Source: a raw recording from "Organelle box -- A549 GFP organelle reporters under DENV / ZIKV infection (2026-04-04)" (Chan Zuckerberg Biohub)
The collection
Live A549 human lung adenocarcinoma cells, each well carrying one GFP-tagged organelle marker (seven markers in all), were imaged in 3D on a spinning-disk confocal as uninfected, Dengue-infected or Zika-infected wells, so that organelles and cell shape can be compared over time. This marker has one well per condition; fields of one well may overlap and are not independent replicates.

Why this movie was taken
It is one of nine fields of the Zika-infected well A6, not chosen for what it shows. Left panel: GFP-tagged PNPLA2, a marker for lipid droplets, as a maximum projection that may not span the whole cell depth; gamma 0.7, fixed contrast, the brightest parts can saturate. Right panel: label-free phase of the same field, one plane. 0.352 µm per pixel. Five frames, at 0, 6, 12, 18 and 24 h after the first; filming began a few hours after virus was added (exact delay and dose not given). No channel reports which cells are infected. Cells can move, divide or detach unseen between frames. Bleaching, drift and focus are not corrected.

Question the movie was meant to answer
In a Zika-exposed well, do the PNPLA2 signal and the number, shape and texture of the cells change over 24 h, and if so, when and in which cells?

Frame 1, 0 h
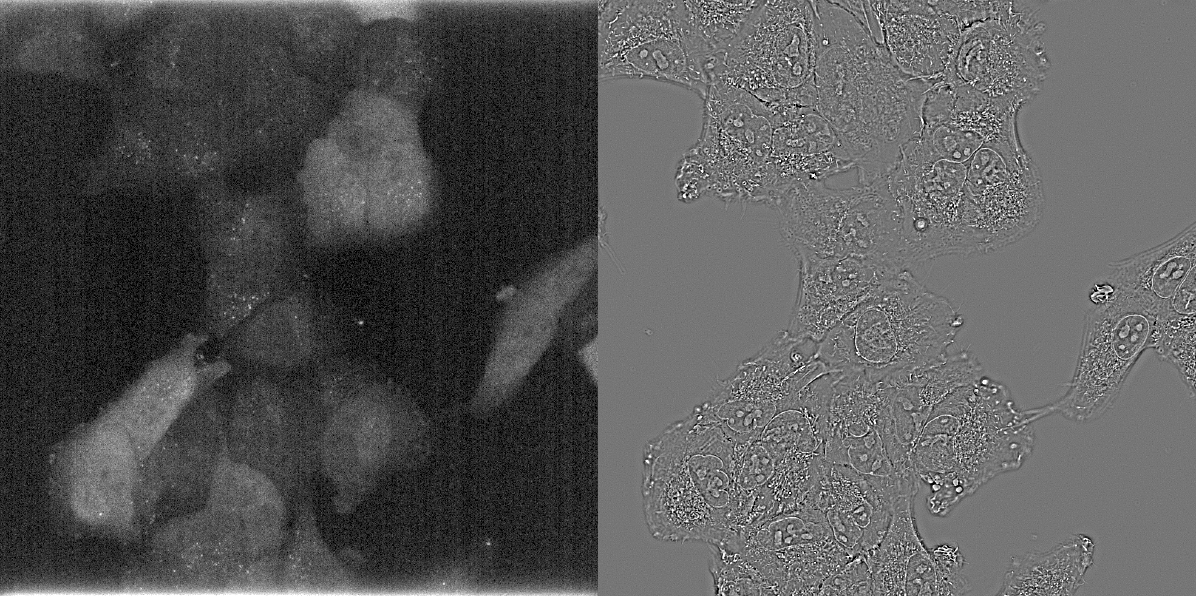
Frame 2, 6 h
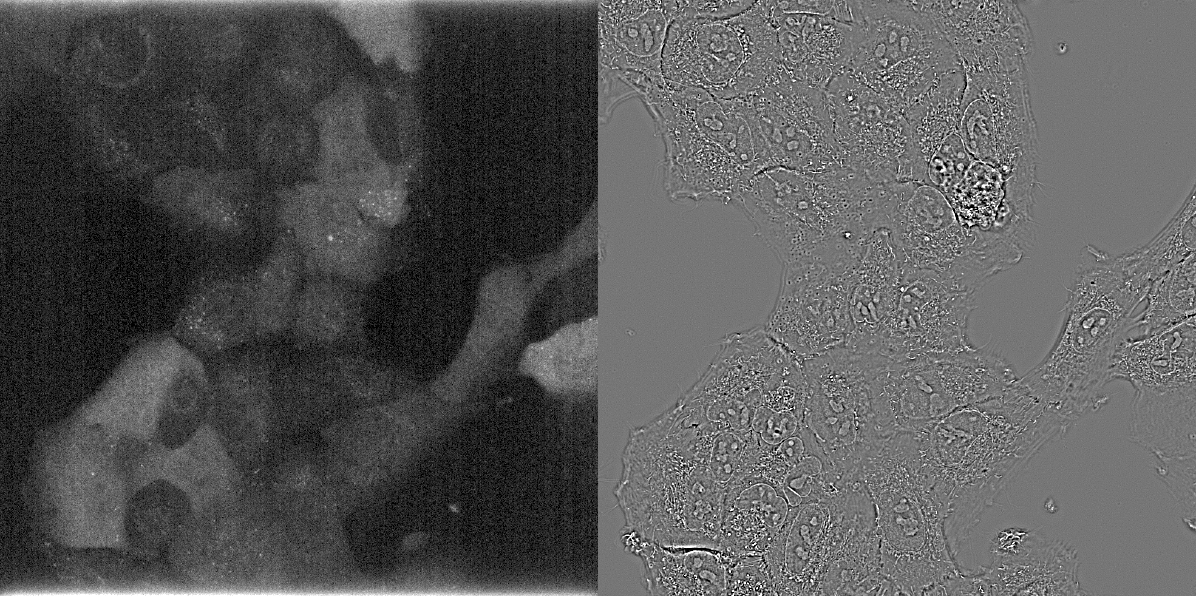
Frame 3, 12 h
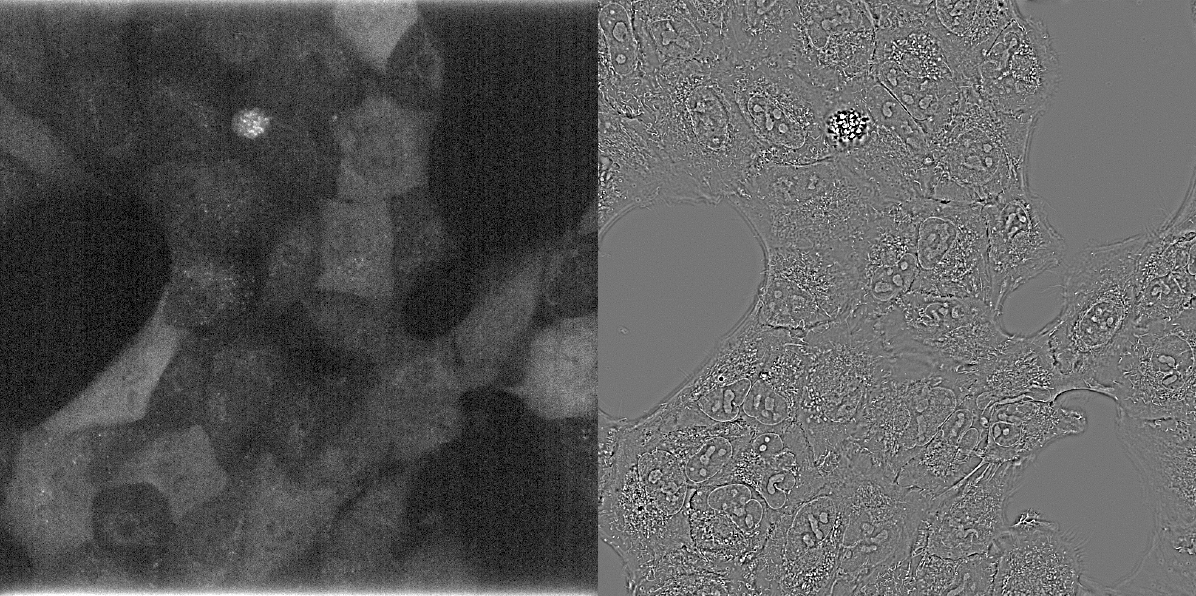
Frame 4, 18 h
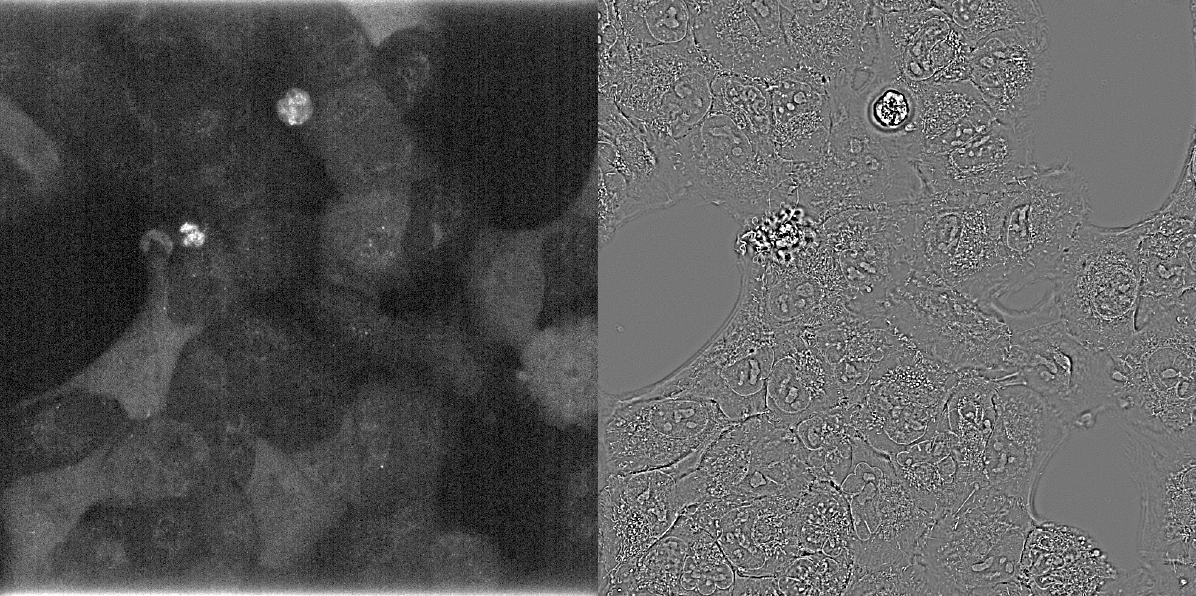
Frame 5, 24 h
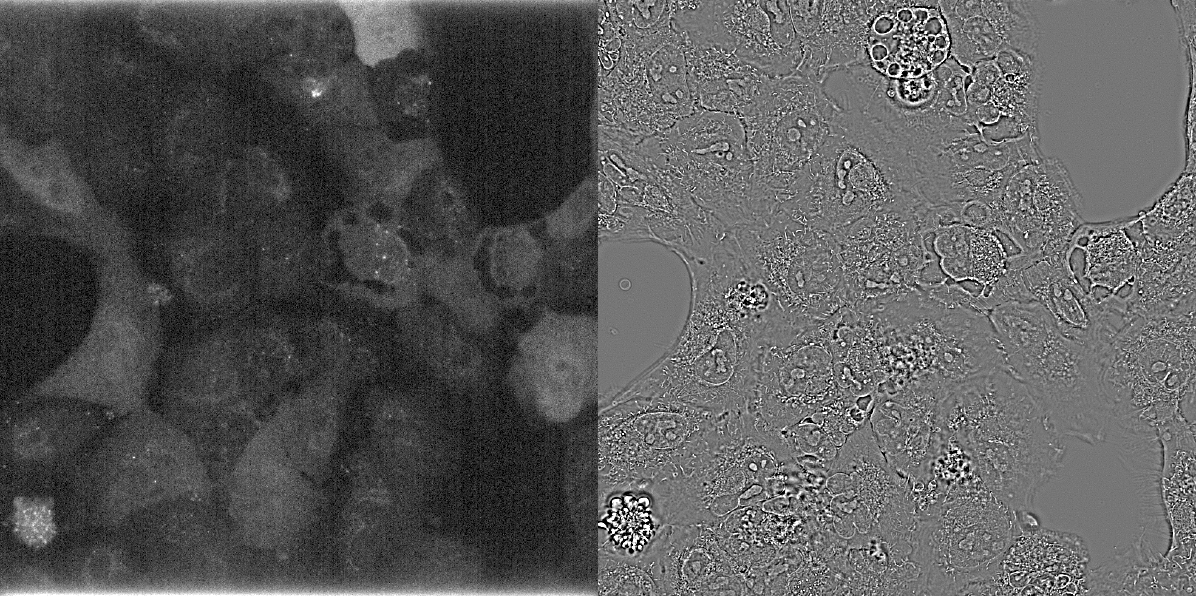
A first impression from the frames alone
Cell bodies ringed by peripheral, scalloped, marker-poor voids with a labelled rim outside them. Seen: at 24 h, smooth rounded voids that exclude most tagged PNPLA2 partly surround granular cell bodies. Around the two brighter bodies a thin labelled rim or strip lies beyond the voids. The cells at these sites were flat and void-free at 18 h. The notes report the same form in a second Zika field and in none of three uninfected fields. Known: Zika can drive ER-derived vacuolation with paraptosis-like death, usually described as vacuoles within the cytoplasm, often near the nucleus. Inference: a peripheral ring is a less obvious geometry. It could be swollen ER or macropinocytic vacuoles pushed to the cell edge, fluid collecting between a retracting body and its anchored margin or neighbours, or one cell enclosing another. Rounded, scalloped outlines fit vacuoles somewhat better than straight retraction fibres, but a projection and a single phase plane cannot decide.

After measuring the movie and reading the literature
Clear pockets ring some virus-exposed cells late on
At 24 hours clear, rounded pockets bordered a few cells in 3 of 4 virus-exposed fields and none in 2 uninfected fields, but what the pockets are, and whether the virus caused them, is untested.

The tests that would decide this (infection stain, membrane marker, extracellular dye, z-stack, replicate wells) could not be run. What follows is what can be seen.

At 24 h clear rounded spaces border 3 of 3 named cells in this field; they were not there 6 h earlier, and phase and fluorescence agree. GFP in them is 206-238 against 404-526 in the bodies and 166-172 in medium. Two of the three cells have label beyond the spaces. Above cell 1, and below cell 2, it lies where label already lay at 18 h; below cell 1, and partly left of cell 2, it lies where the image was dim and may be a neighbour. The third has no rim of its own. The voids are confirmed; a rim belonging to the same cell is not.

About 3 cells in Zika 4 and 1 in Dengue 1 show the same form. Zika 0 has only a honeycomb-vacuolated cell, and uninfected 1 and 6 have none. That is 3 of 4 virus-exposed against 0 of 2 uninfected fields, p = 0.2 by hand, from one well each and an unblinded reader. It does not establish a link to virus, and the Dengue cell speaks against one specific to Zika.

Other measurements count against a firm reading. Void phase texture is well above that of medium and one Zika 4 void has GFP above medium. The only working detector found 7 of 12 known voids, 2 of 6 here, and also marked uninfected fields at looser thresholds. A projection that misses part of the cell could leave out cytoplasm over the voids or merge rim and void from different heights.

My best reading, about 55%, is ordinary cytopathic change: compaction with fluid spaces at the margin, some perhaps vacuoles (cell 1's round space has label on both sides), some perhaps pockets left by retraction (Zika 4's crescents abut bright neighbours). Cause and membrane identity are inferred.

The record reports none of this and has no paper. Nearest opened are Zika-infected A549 that round from about 24 h after infection and a review of Zika-driven ER vacuolation. The primary vacuolation paper could not be opened. Only the marginal arrangement with an outer strip, in 2 cells, is left as possibly new, so I score it low. The next step is the archived z-stack and virtual membrane channel.

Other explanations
On cause: well, handling, density or time effect unrelated to virus, about 40%: 0 of 2 uninfected fields is too few and one well per condition cannot exclude it. Imaging or depth artefact accounting for the voids, about 5%: two channels agree, but the projection may not span the cell. On geometry in the main field (rough, sums to one): vacuoles only, ER-derived and paraptosis-like, 25%: FOR rounded outlines, septa, vacuolated neighbours, Zika literature; AGAINST no ER marker, voids lie outside nucleus and granular body. Macropinocytic vacuoles only, 8%: would also be clear; no tracer. Retraction or intercellular fluid only, 27%: FOR marginal position, near-medium GFP; AGAINST the round void within label above cell 1. Mixture of vacuoles and retraction, 35%. Cell enclosed in another, 5%: no engulfing nucleus identified, not tested.

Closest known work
Nearest opened in the same cell line: PMC9431523 (passages read), Zika in A549, rounding and impedance decline from about 24 h after infection, detachment about 60 h; same timing class and shape change, no marginal voids in the passages. Nearest opened for vacuoles: PMC6971992 (review, passages read), which summarises Monel et al. 2017: ER-derived cytoplasmic vacuoles and paraptosis-like death in Zika-infected cells; no peripheral ring with an outer rim described. Monel itself, PMC5470047, could not be opened, so it is an unchecked and serious possible precedent. PMC9555206 (passages read): 217 of 247 Zika-infected neural progenitors vacuole-positive. PMC7508361 (passages read): vacuolation of Zika-infected myoblasts at 48 h. PMC5850402 (passages read): live DIC of Zika-infected A549, death called apoptosis, no voids in passages read. PMC9267113 (abstract only): drug-induced methuosis vacuoles in A549, so these cells can vacuolate without virus. Left as possibly new: only the marginal arrangement with an outer labelled strip, seen in 2 cells.

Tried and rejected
Two closed-contour detectors failed their positive control: a check found nothing; a check missed all 11 listed Zika 3 and Zika 4 voids. The third returned 7 of 12 listed voids at score 0.58 or above and 5 of 12 at 0.8 or above, but only 2 of 6 and 1 of 6 in the main movie. (My first draft said 6 and 4 of 12; 7 and 5 are right.) Its separation depends on threshold. At 24 h, in the order Zika 3, Zika 4, Zika 0, Dengue 1, uninfected 1, uninfected 6: at 0.6, 7, 13, 4, 3, 1, 2; at 0.7, 5, 8, 1, 2, 0, 1; at 0.8, 3, 6, 1, 2, 0, 0. Uninfected 6 also scored 3 at 0 h at 0.6 and 1 at 18 h at 0.8. The overlay shows hits on nuclei and debris in virus fields, so the excess is partly false. It is not used as evidence for the claim. Rejected as tests: void texture (edge ringing), mean phase (same in bodies), and the rim as proof that voids are intracellular. 'None of three uninfected' is unverified; I checked two.

